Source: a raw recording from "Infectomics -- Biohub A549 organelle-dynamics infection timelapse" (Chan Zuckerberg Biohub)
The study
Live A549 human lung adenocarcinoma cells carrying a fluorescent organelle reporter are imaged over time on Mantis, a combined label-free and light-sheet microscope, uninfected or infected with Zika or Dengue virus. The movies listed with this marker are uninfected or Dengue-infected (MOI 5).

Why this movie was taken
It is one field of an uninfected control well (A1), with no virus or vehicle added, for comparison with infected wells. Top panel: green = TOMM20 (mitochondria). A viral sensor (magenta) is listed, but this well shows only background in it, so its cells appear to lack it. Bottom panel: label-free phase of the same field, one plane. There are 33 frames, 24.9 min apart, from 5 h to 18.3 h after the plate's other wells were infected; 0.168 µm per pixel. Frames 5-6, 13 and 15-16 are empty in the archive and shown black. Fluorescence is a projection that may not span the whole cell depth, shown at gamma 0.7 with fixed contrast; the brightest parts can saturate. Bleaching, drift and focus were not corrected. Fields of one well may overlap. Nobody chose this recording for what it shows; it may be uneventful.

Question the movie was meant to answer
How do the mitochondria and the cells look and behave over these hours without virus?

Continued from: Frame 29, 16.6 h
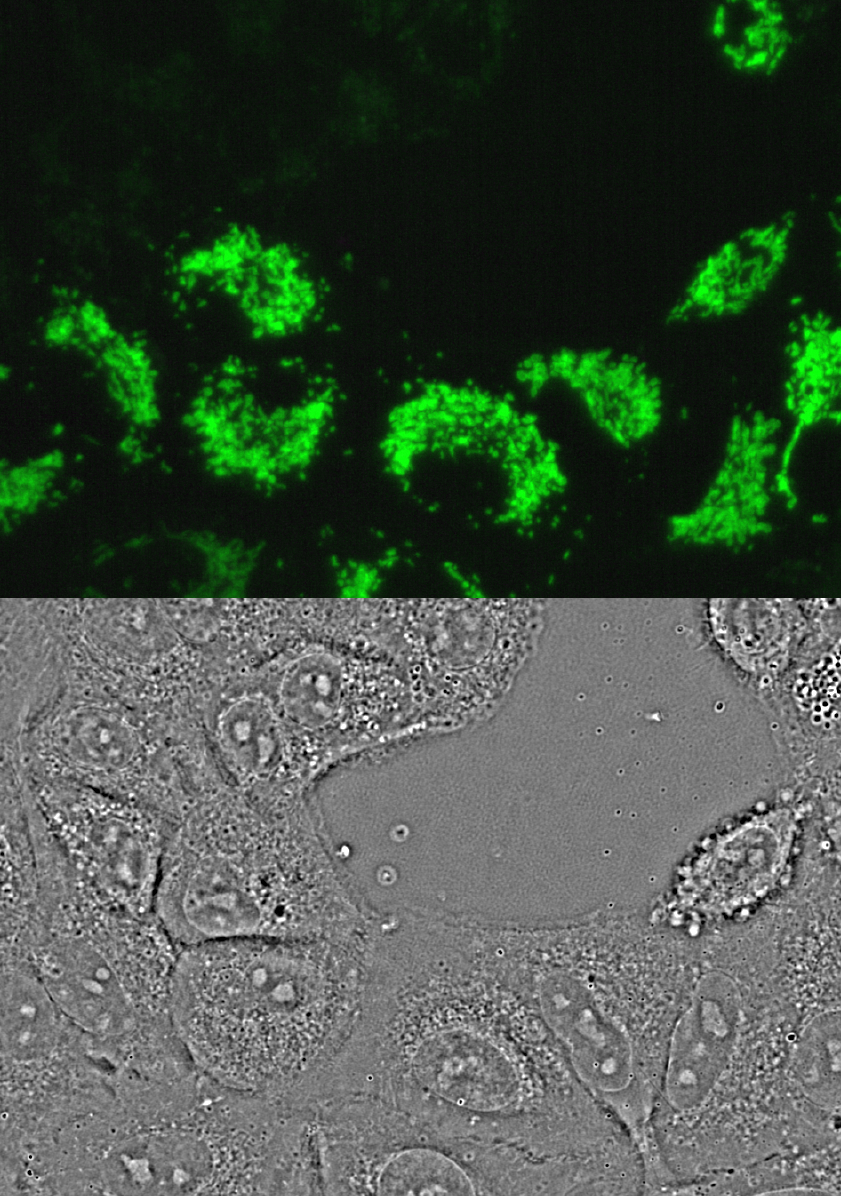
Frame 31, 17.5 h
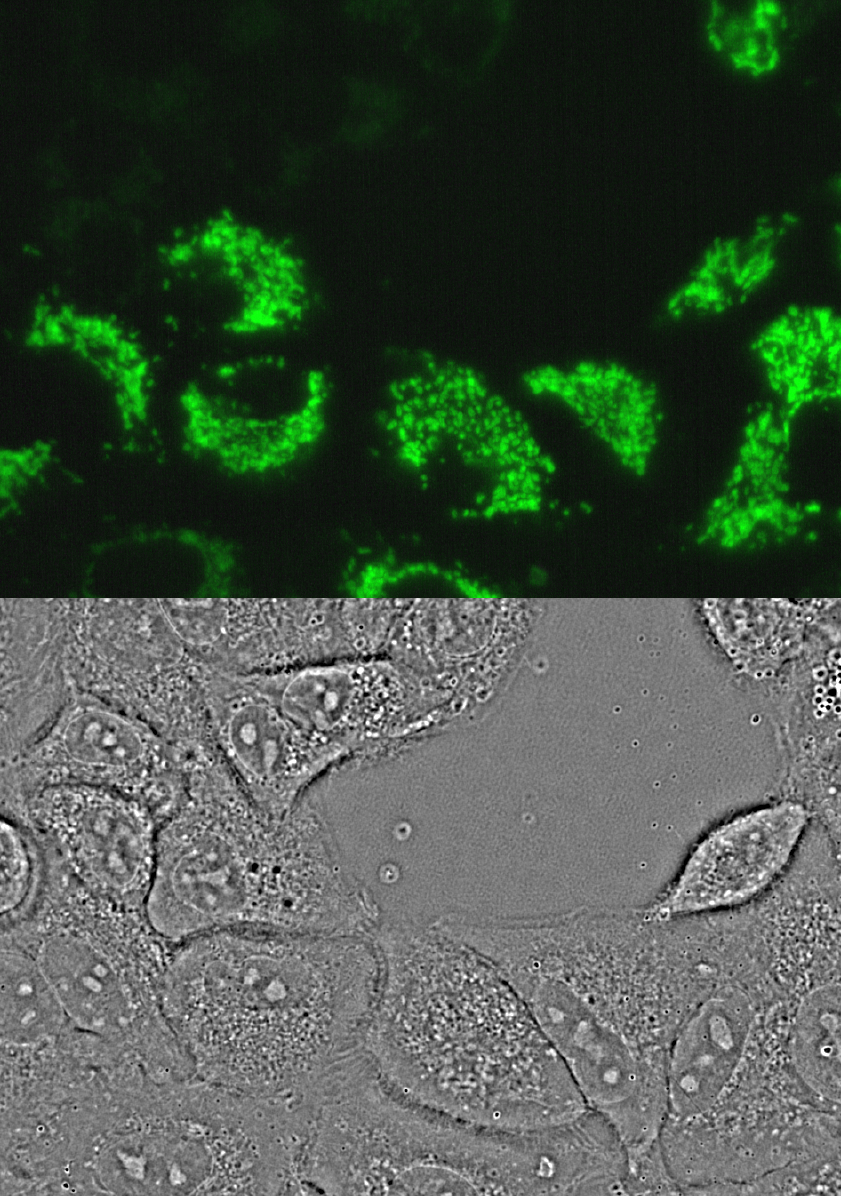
The middle cell is probably entering mitosis. It still had a nucleus with nucleoli at 17.1 h, but by 17.5 h no nuclear outline is recognisable in its coarse, granular interior, while neighbouring nuclei stay distinct in the same plane. It has drawn into a compact, sharply bordered shape, with fine strands along its border with the stacked pair, probably retraction fibres. TOMM20 marks shorter, well-separated mitochondria, and the arch around the nucleus has become a looser field with a smaller clear area. Fission, probably Drp1-driven, fits this, but a thicker, refocused cell could look similar. Chromosomes are unresolved, and it is not yet spherical. The nuclear movement noted at 16.6 h may therefore have been an early part of pre-mitotic remodelling.

At the left edge of the patch another rounded, sharply bordered cell comes partly into view at 17.1 h; it may also be in mitosis, but too little of it is visible to tell.

The right-edge post-mitotic cell loses its beaded margin between 17.1 and 17.5 h and becomes a smooth spindle. Blebbing may have paused, or the single imaged plane may miss the blebs. Its mitochondria persist, which further argues against death. The gap stays open.

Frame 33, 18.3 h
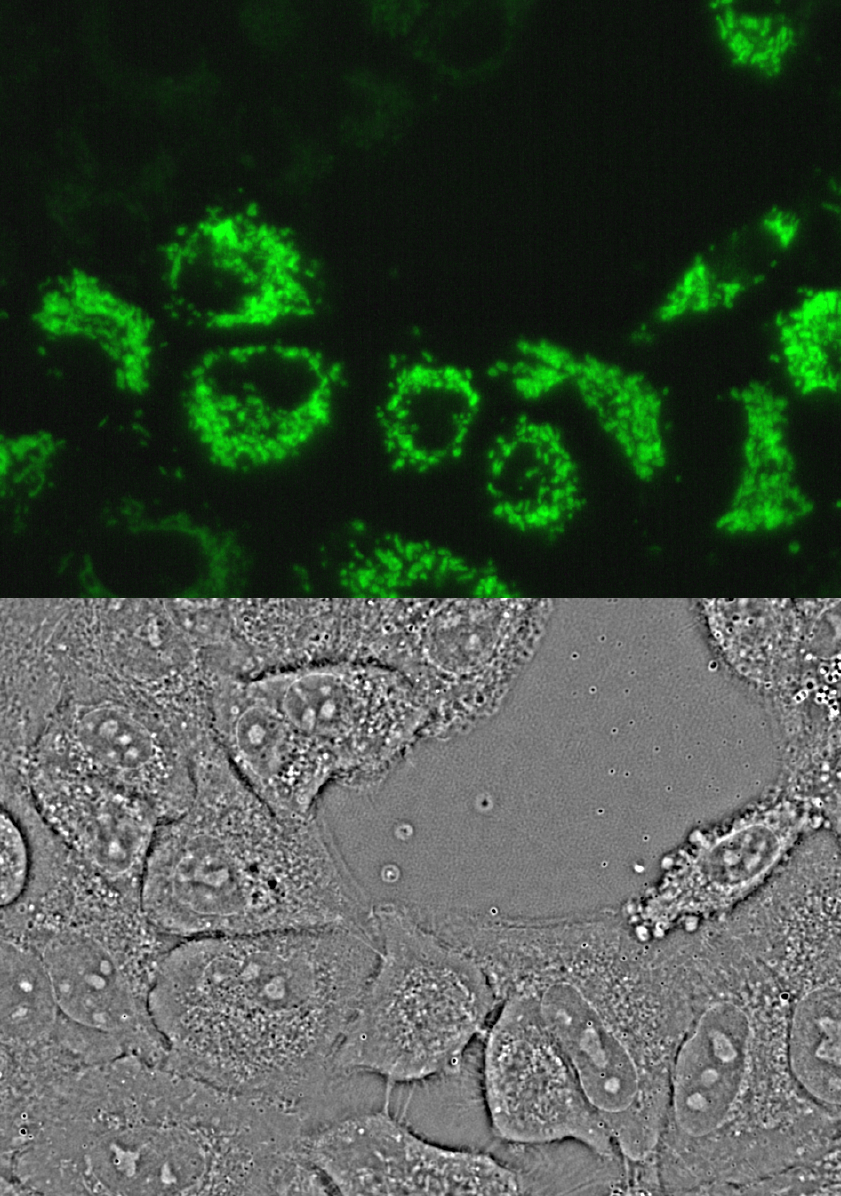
The middle cell's suspected mitosis is confirmed: it became a sphere by 17.9 h and two separate daughters by 18.3 h, so anaphase and furrowing fit within about 25 minutes. This is the clearest view of mitochondrial sharing in the movie. In the round cell, TOMM20 marks short, dispersed pieces surrounding a sparser centre, where the spindle and chromosomes probably exclude most organelles. The two daughters carry nearly equal TOMM20 signal, within about 5% in this projection, so the dispersed pieces were shared almost evenly. In each they form a ring, probably around a re-forming nucleus. The daughters are already flattening, but neither nucleus is distinct yet.

Beneath them, a new opening is crossed by thin tethers. The cell below has also drawn in, its nucleus is no longer clear and its mitochondrial arc has become a broader field; it may be preparing to divide. The cell at the left edge of the patch is still round, at least 75 minutes after it came into view, longer than the other roundings here; mitosis or poor attachment could explain it.

The right-edge cell starts to bleb again at 17.9 h and is heavily beaded by 18.3 h. Its mitochondria now flank a visible nucleus; stress or early death cannot be excluded.

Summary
These uninfected A549 cells formed a living, cycling epithelial patch in which mitochondria were reshaped mainly by cell division and nuclear position. In interphase, TOMM20-marked mitochondria were mostly short rods crowded beside the nucleus. They shifted between caps, crescents and rings over hours, probably through microtubule transport and local fusion and fission.

Cells divided at about 6.2–7.5 h (missing frames hide the cleavage), 9.6–10.4 h, 13.3–13.7 h and 17.5–18.3 h; the right-edge cell probably divided at 13.3–14.1 h. A third cell that rounded at 13.3 h had no identifiable sister, and a round cell cut by the left edge from 17.1 h stayed round to the end. Rounding and furrowing were fast, while the daughters of the first three divisions regained nuclei with nucleoli and flattened within about 75 minutes. In the middle cell, mitochondria became short and dispersed, and by 18.3 h both daughters held a ring of them, with nearly equal TOMM20 signal.

Neighbours closed the narrow end of the cell-free gap by 8.7 h, and the visible gap kept shrinking slowly, to roughly 40% less area by 18.3 h, without closing. One right-edge cell had a blebby margin from 14.1 to 17.1 h and again from 17.9 h.

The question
The movie answers this partly but usefully. Without virus, mitochondria are mostly short, perinuclear rods whose layout changes from hour to hour, as the 5.0, 8.7, 13.3 and 16.6 h frames show. Perinuclear crowding, rings and mitotic dispersal therefore cannot by themselves be read as Dengue effects; caps and rings also appear in other uninfected fields and in a Dengue-infected one. Most cells stay spread and several divide; the 17.5–18.3 h frames show mitochondrial sharing best. The movie cannot give fusion or fission rates at 25-minute spacing, nor membrane potential or respiration. Few cells are bright enough to follow, frames are missing, and projection depth and focus affect apparent shape. One field does not represent the well, and a real comparison requires many infected fields.

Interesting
1. The right-edge cell blebs hours after its probable division, apart from a smooth spell at 17.5 h, while keeping a nucleus and mitochondria. The parent cell's margin was already beaded at 11.7 h and smooth at 12.1 h, so this may be a recurring state rather than failed recovery from mitosis. It could mean poor adhesion, unstable cortex, light stress or early death, and a single phase plane may exaggerate the on-off pattern. The blebbing is clear but its cause is not. Longer imaging with caspase and annexin V reporters, ROCK inhibition and a lower light dose would help separate these.

2. The first-division daughters start with near mirror-image mitochondria (8.7 h) and then diverge, while their nuclei move apart, from about 8 to about 21 µm between centres by 18.3 h. Inherited centrosome geometry could set the starting layout, with local contacts and cell separation later overriding it. I am moderately sure of the pattern, from one pair. Labelled centrosomes and microtubules in many sister pairs would test it.

3. The middle cell's nucleus moved about 5 µm toward the gap (15.0–16.6 h) before mitosis. This could be pre-mitotic remodelling or coincidence; the movement is clear, the link is weak. Tracking nuclei with a cell-cycle reporter, then perturbing dynein or myosin, would distinguish these.

